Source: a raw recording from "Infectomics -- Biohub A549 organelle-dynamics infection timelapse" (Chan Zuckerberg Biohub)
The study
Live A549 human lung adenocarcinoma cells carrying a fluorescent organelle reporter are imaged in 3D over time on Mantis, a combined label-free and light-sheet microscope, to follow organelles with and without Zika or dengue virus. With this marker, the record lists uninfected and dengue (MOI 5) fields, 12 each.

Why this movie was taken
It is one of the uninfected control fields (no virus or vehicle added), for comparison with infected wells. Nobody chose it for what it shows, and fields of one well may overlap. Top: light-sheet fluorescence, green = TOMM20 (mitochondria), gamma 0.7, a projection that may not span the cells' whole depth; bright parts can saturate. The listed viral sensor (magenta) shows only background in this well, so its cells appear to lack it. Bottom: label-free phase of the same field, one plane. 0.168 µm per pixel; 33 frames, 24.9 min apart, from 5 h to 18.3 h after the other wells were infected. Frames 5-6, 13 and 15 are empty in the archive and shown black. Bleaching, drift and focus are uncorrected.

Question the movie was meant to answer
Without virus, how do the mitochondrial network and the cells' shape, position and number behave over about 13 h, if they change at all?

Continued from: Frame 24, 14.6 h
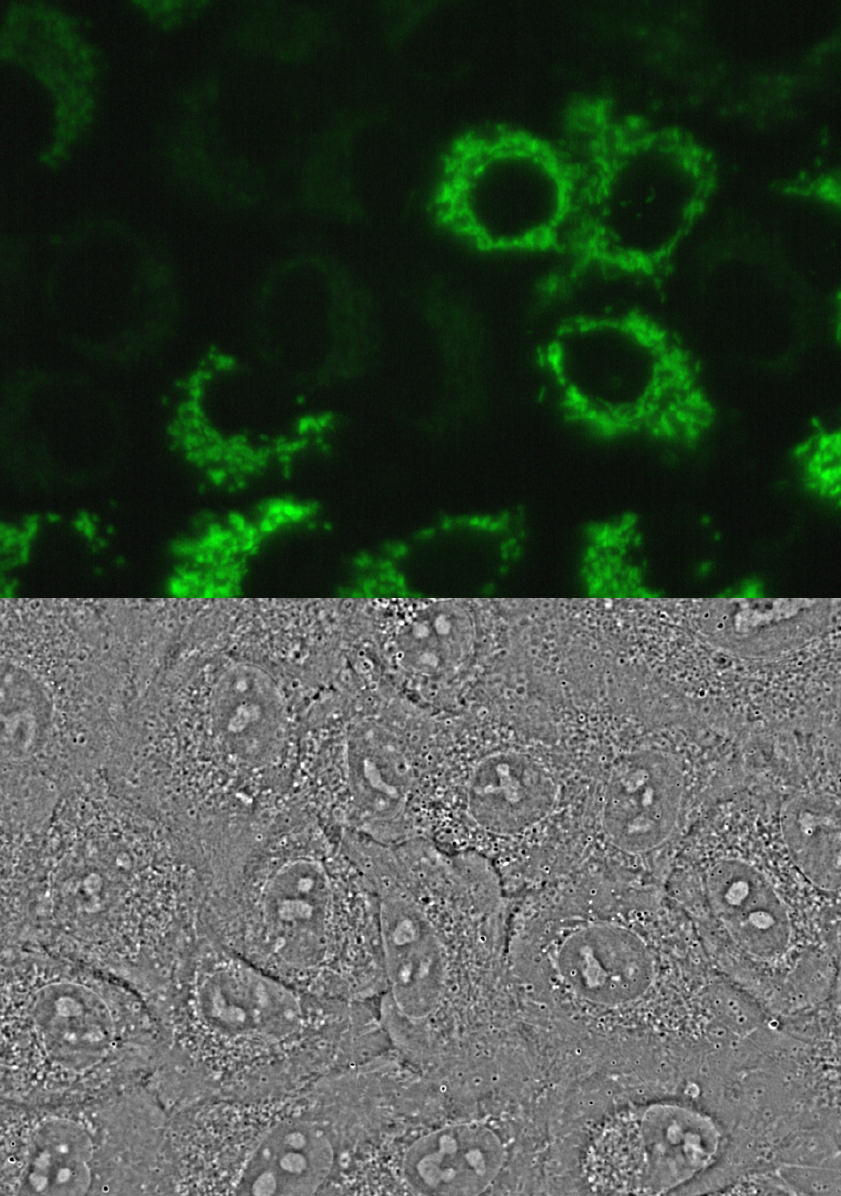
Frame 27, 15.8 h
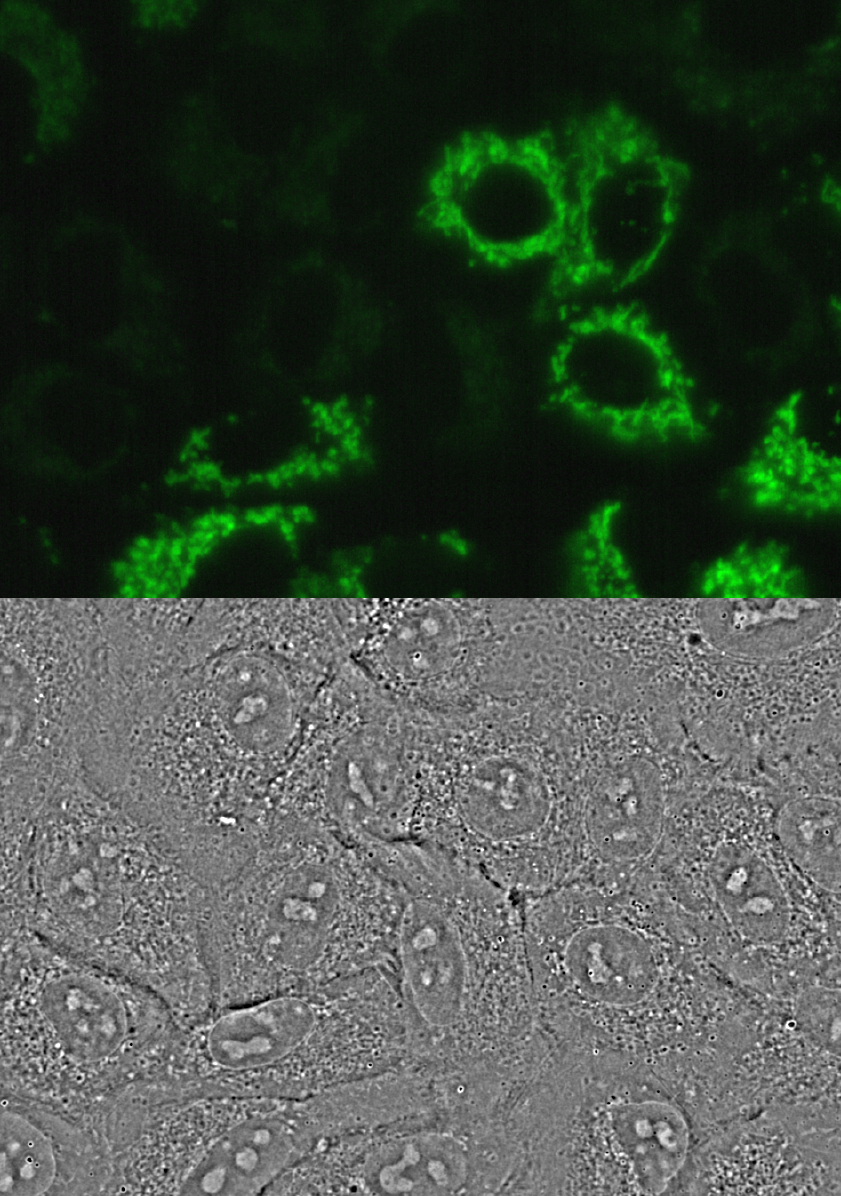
The sheet stays in interphase while its lower row continues to move past the cells above. From 14.6 to 15.8 h the four nuclei along the bottom edge shift left by about 4–7 µm, now including the lower-right corner cell, and the right-edge cell comes into view with its mitochondria and nucleus. The oval cell's nucleus barely moves and the TOMM20-weak central cell's moves slightly the other way, so drift cannot explain this. It is probably coordinated crawling along remodelling junctions. The central slit narrows to a seam.

The upper lower-left daughter's nucleus completes its rotation by 15.0 h, about half a turn in all, with the large nucleolus now at the bottom, and then holds that orientation. It drops and elongates beneath a sharp upper border, perhaps squeezed by its neighbour. Its mitochondria have followed the turn: most now lie below and at the right end of the nucleus, reversing the earlier polarity, with a smaller cluster left behind at the other end. The matching sense and timing support a shared turning of nucleus and microtubules, but neither is labelled here.

The lower-right corner cell flattens without dividing, supporting local contraction, and its mitochondria taper into an upward tip. The oval cell's lower-right pile thins into a more even ring. Crisper threads at 15.0–15.4 h are mostly focus, not new fusion.

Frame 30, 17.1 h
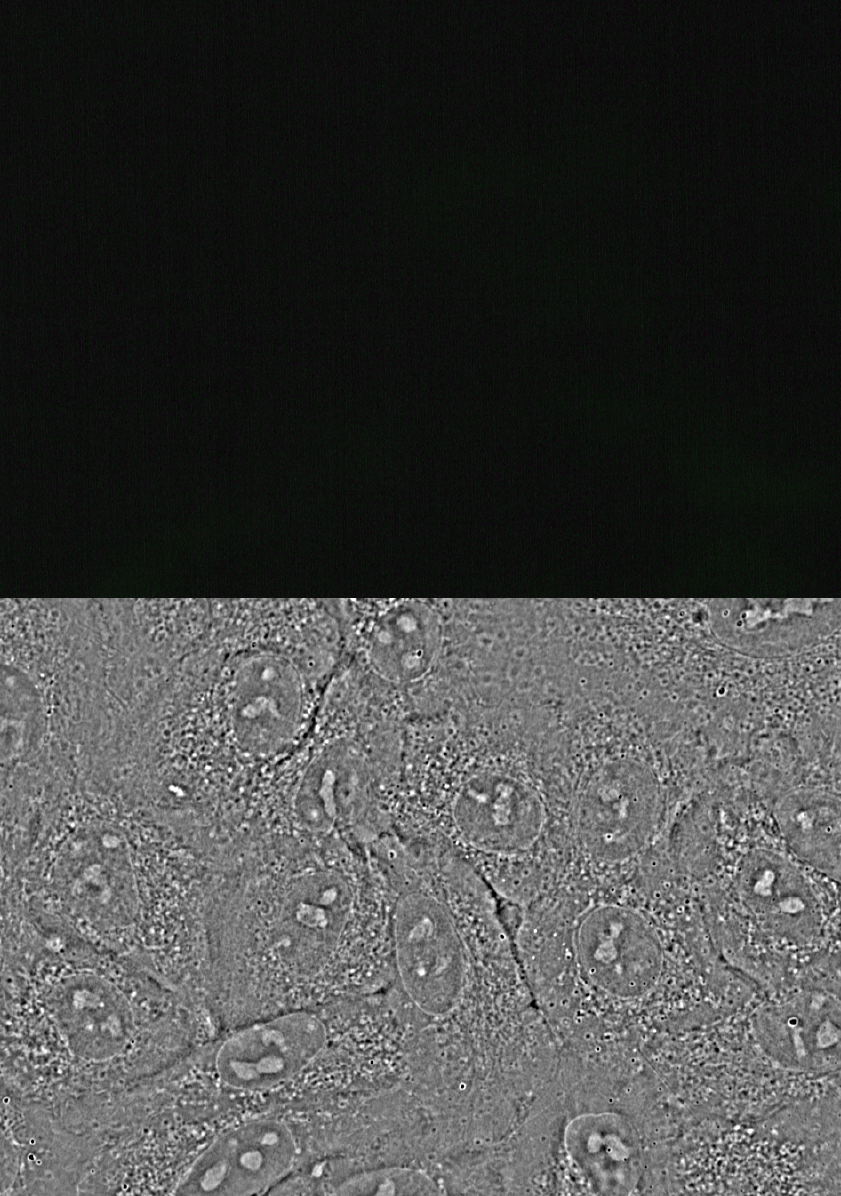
The uninfected sheet stays in interphase and keeps remodelling, with no cell dividing or dying. The complete disappearance of TOMM20 signal at 17.1 h is almost certainly an imaging failure: every cell goes dark between consecutive frames, while nuclei, nucleoli and granular cytoplasm stay intact. It says nothing about mitochondrial loss.

Where the TOMM20-weak central cell, the upper-left bright cell and the oval cell meet, the seam opens into a small triangular gap by 16.2–16.6 h, then narrows by 17.1 h. Contraction pulling on this multicellular junction, followed by respreading, probably explains this.

The lower row no longer moves as one. The mitochondria-bright cell's nucleus stalls, moving about 1 µm, while the lower-right corner cell's nucleus moves a further 8 µm left and its left neighbour's about 4 µm; the right-edge cell's nucleus comes more into view. Individual crawling or local pushing now fits better than a shared drive.

Until 16.6 h, mitochondria stay perinuclear. The right-edge cell's mass spreads leftward, and the upper lower-left daughter's crescent thins between clusters at both nuclear ends. The oval cell's nucleus rounds and its lower-right pile returns, so the evening-out I noted was transient.

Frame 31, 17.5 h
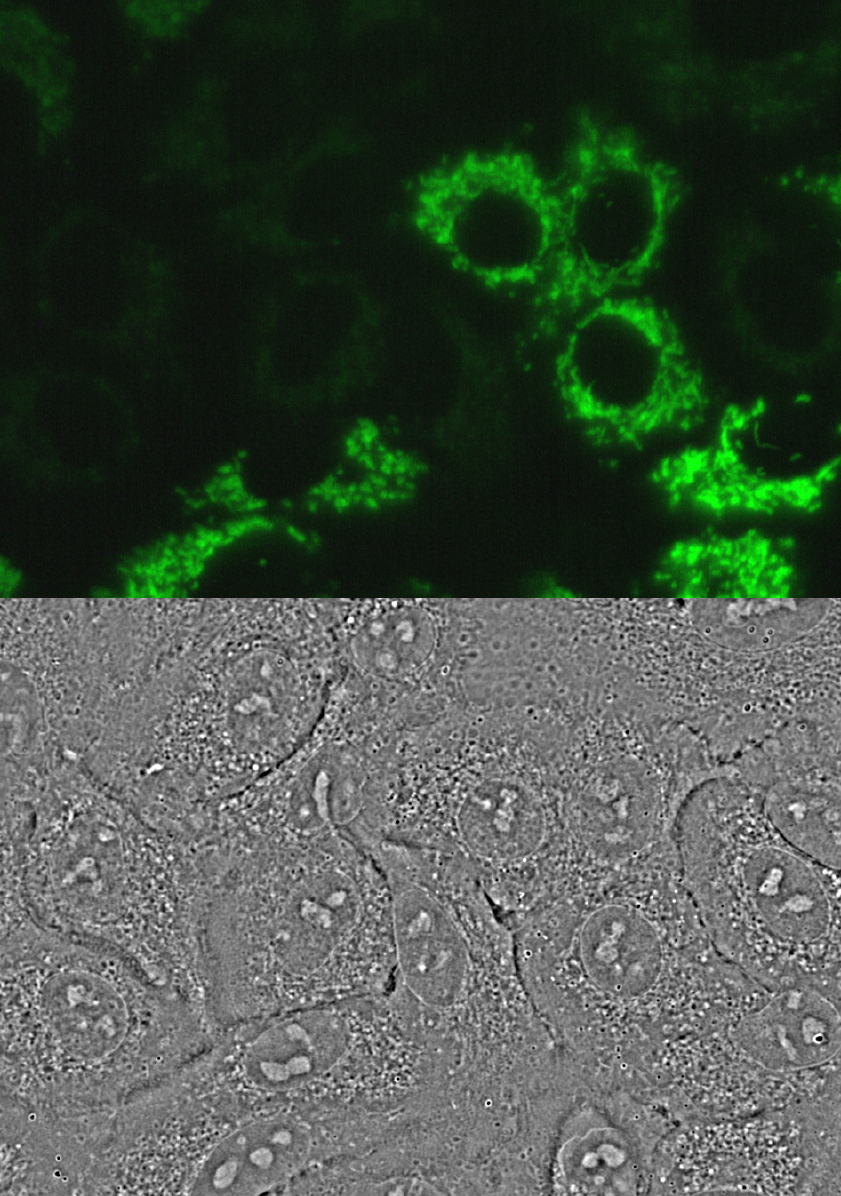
The TOMM20 signal returns in all the reporter-bright cells in the same perinuclear arrangement, confirming that the dark frame was an imaging failure and that the mitochondria were there throughout. The upper bright cells and the oval cell keep continuous rings with short rods and a few threads. The right-edge cell holds a dense one-sided mass with an upward arm beside its nucleus, plus a few isolated tubules. The upper lower-left daughter still has clusters at both nuclear ends, the larger at the right.

The sheet stays in interphase, with clear nucleoli and no division or death. The small central gap stays narrow but open. Two lower-left nuclei move about 2–4 µm to the right while the right-edge nucleus moves slightly left, so the lower row's shared leftward movement is over; local pushing and pulling is likelier now. Seams sharpen around many cells at once, which probably reflects a shifted focal plane more than sheet-wide contraction; some border sharpening I attributed to contraction earlier may have the same cause.

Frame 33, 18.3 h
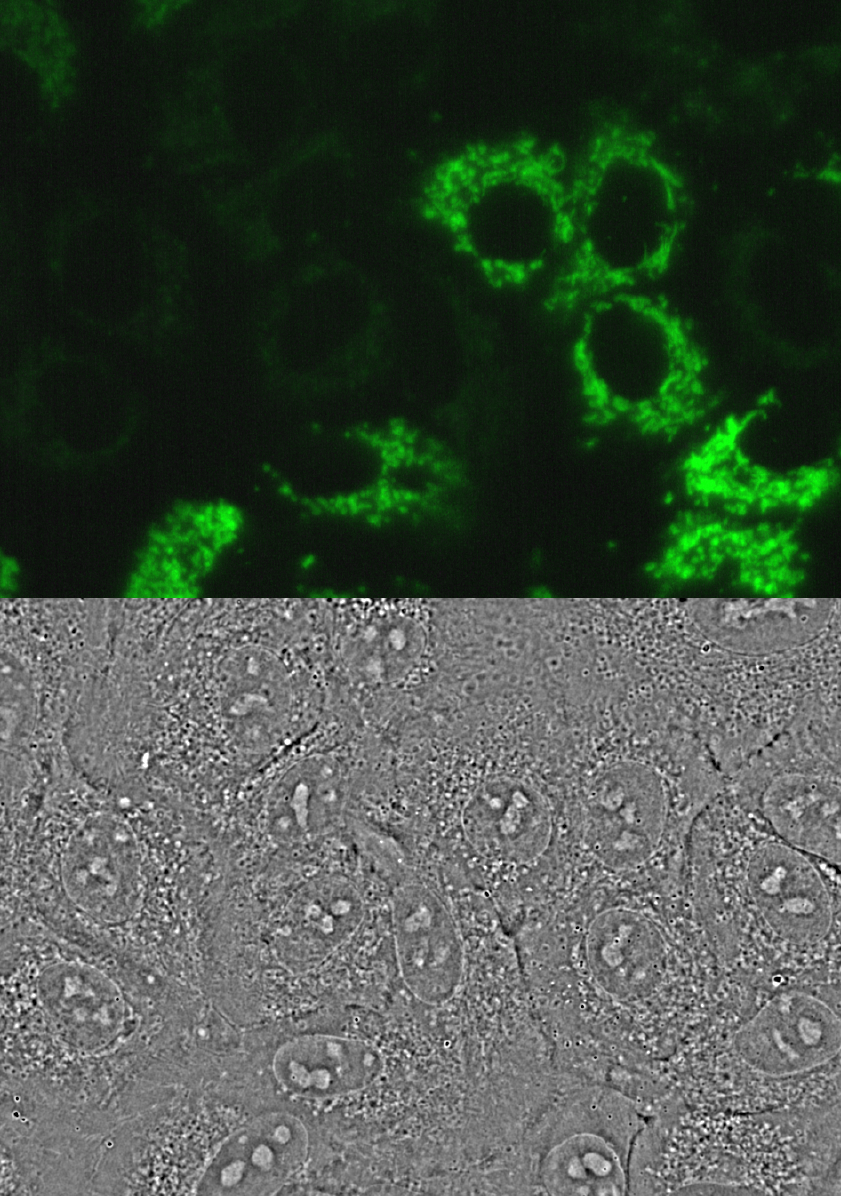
The sheet ends in interphase, with clear nucleoli and no division or death, while two lower cells reposition their mitochondria. In the upper lower-left daughter, the clusters at the two nuclear ends become joined by a beaded crescent under the nucleus by 17.9 h. By 18.3 h nearly all its mitochondria lie at the right end, with only a thin tail on the left, so the reversal begun earlier is complete. The nucleus also shifts about 5 µm to the right and slightly down, so the mitochondria are ahead of it; microtubule transport, cell movement or a changed imaging depth could contribute. The cell below it loses the arm over its nucleus and gathers a dense mass on one side. The oval cell's ring breaks and returns, and seams fade around many cells at once, supporting a focal effect; the central gap nearly closes.

Over 13 h, two cells clearly divided and two more most likely did, all by 10.4 h, and the sheet closed its large gaps. Later, cells mainly changed shape and crept past one another. Mitochondria stayed perinuclear but moved repeatedly around the nucleus, so such repositioning alone would not signal dengue infection.

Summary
Uninfected A549 cells spread, divide and crawl while their mitochondria, marked by TOMM20, stay gathered around the nucleus. Microtubule transport, fusion and fission probably maintain and reshape this network, and actomyosin sets cell shape.

From 5.0 to 6.2 h cells spread into the open gaps. Divisions then cluster. The upper-left cell loses its nucleoli at 6.2 h and reappears at 7.5 h with a much smaller nucleus, so it most likely divided in the blank frames. One lower cell rounds on retraction fibres at 7.5 h and is flat with reforming nucleoli at 7.9 h, most likely a daughter whose sister lies outside the field. Two divisions are clear: one cell rounds by 8.3 h and its daughters have nuclei by 9.2 h; the lower-left cell rounds by 9.2 h and yields two flat cells by 10.4 h. Mitochondria are short and dispersed at rounding, then gather mostly on one side of most daughter nuclei.

From 11.7 h the sheet stays in interphase, sealing its last large hole by 14.6 h. The lower row moves roughly 20 µm to the left between 12.1 and 15.8 h, then stops moving as one, while the two upper bright cells draw together (nuclei 34 µm apart at 10.4 h, 18 µm at 18.3 h). One lower-left daughter's nucleus rotates by about half a turn between 13.3 and 15.0 h, its mitochondria going round with it. No cell visibly dies.

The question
The movie answers partly. Mitochondria move constantly but keep a perinuclear bias (5.0, 13.3, 18.3 h). The upper bright cells mostly keep rings; the oval cell's long tail (8.7 h) gives way to a compact ring (15.8 h). Lower cells rearrange more. Cells flatten, close gaps and migrate past neighbours. Number rises through two clear and two likely divisions (by 10.4 h), but cells crossing the field edges prevent a true count.

Net fusion or fission cannot be judged, given 25-minute spacing, focus changes and limited depth. The blank frames hide the upper-left division and the start of the 7.5 h retraction, and the dark TOMM20 frame at 17.1 h is an imaging failure. One field also cannot define the control range.

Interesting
1. Lower daughter cells keep lopsided mitochondria for hours after division, while the upper bright cells, not seen to divide, keep rings (13.3 h). Polarity may be inherited or follow migration or the centrosome. The upper-left cell, probably a daughter too, has a ring by 9.2 h, which weakens inheritance. Confidence is moderate for the pattern in the lower cells and low for the cause, because position and history are confounded. Centrosome and microtubule labels with lineage tracking, plus nocodazole, would test it.

2. Divisions stop after 10.4 h as gaps close. Crowding, light stress, partial synchrony or chance could explain this; two clear and two likely divisions are too few to choose, so confidence is low. Compare many fields, densities and light doses using a cell-cycle reporter.

3. In one lower-left daughter the nucleoli show the nucleus turning counterclockwise by about 200° in 1.7 h (13.3–15.0 h), and the mitochondrial mass swings round by a similar angle over nearly the same time, while most other nuclei turn far less. Nucleus and microtubules may turn together, or neighbours moving past may roll the nucleus along. Confidence is high that the nucleus rotates, moderate that the mitochondria turn with it, low for the driver. Image full-depth volumes every minute with nuclear and microtubule labels, then inhibit dynein, LINC-complex linkage or myosin II separately.

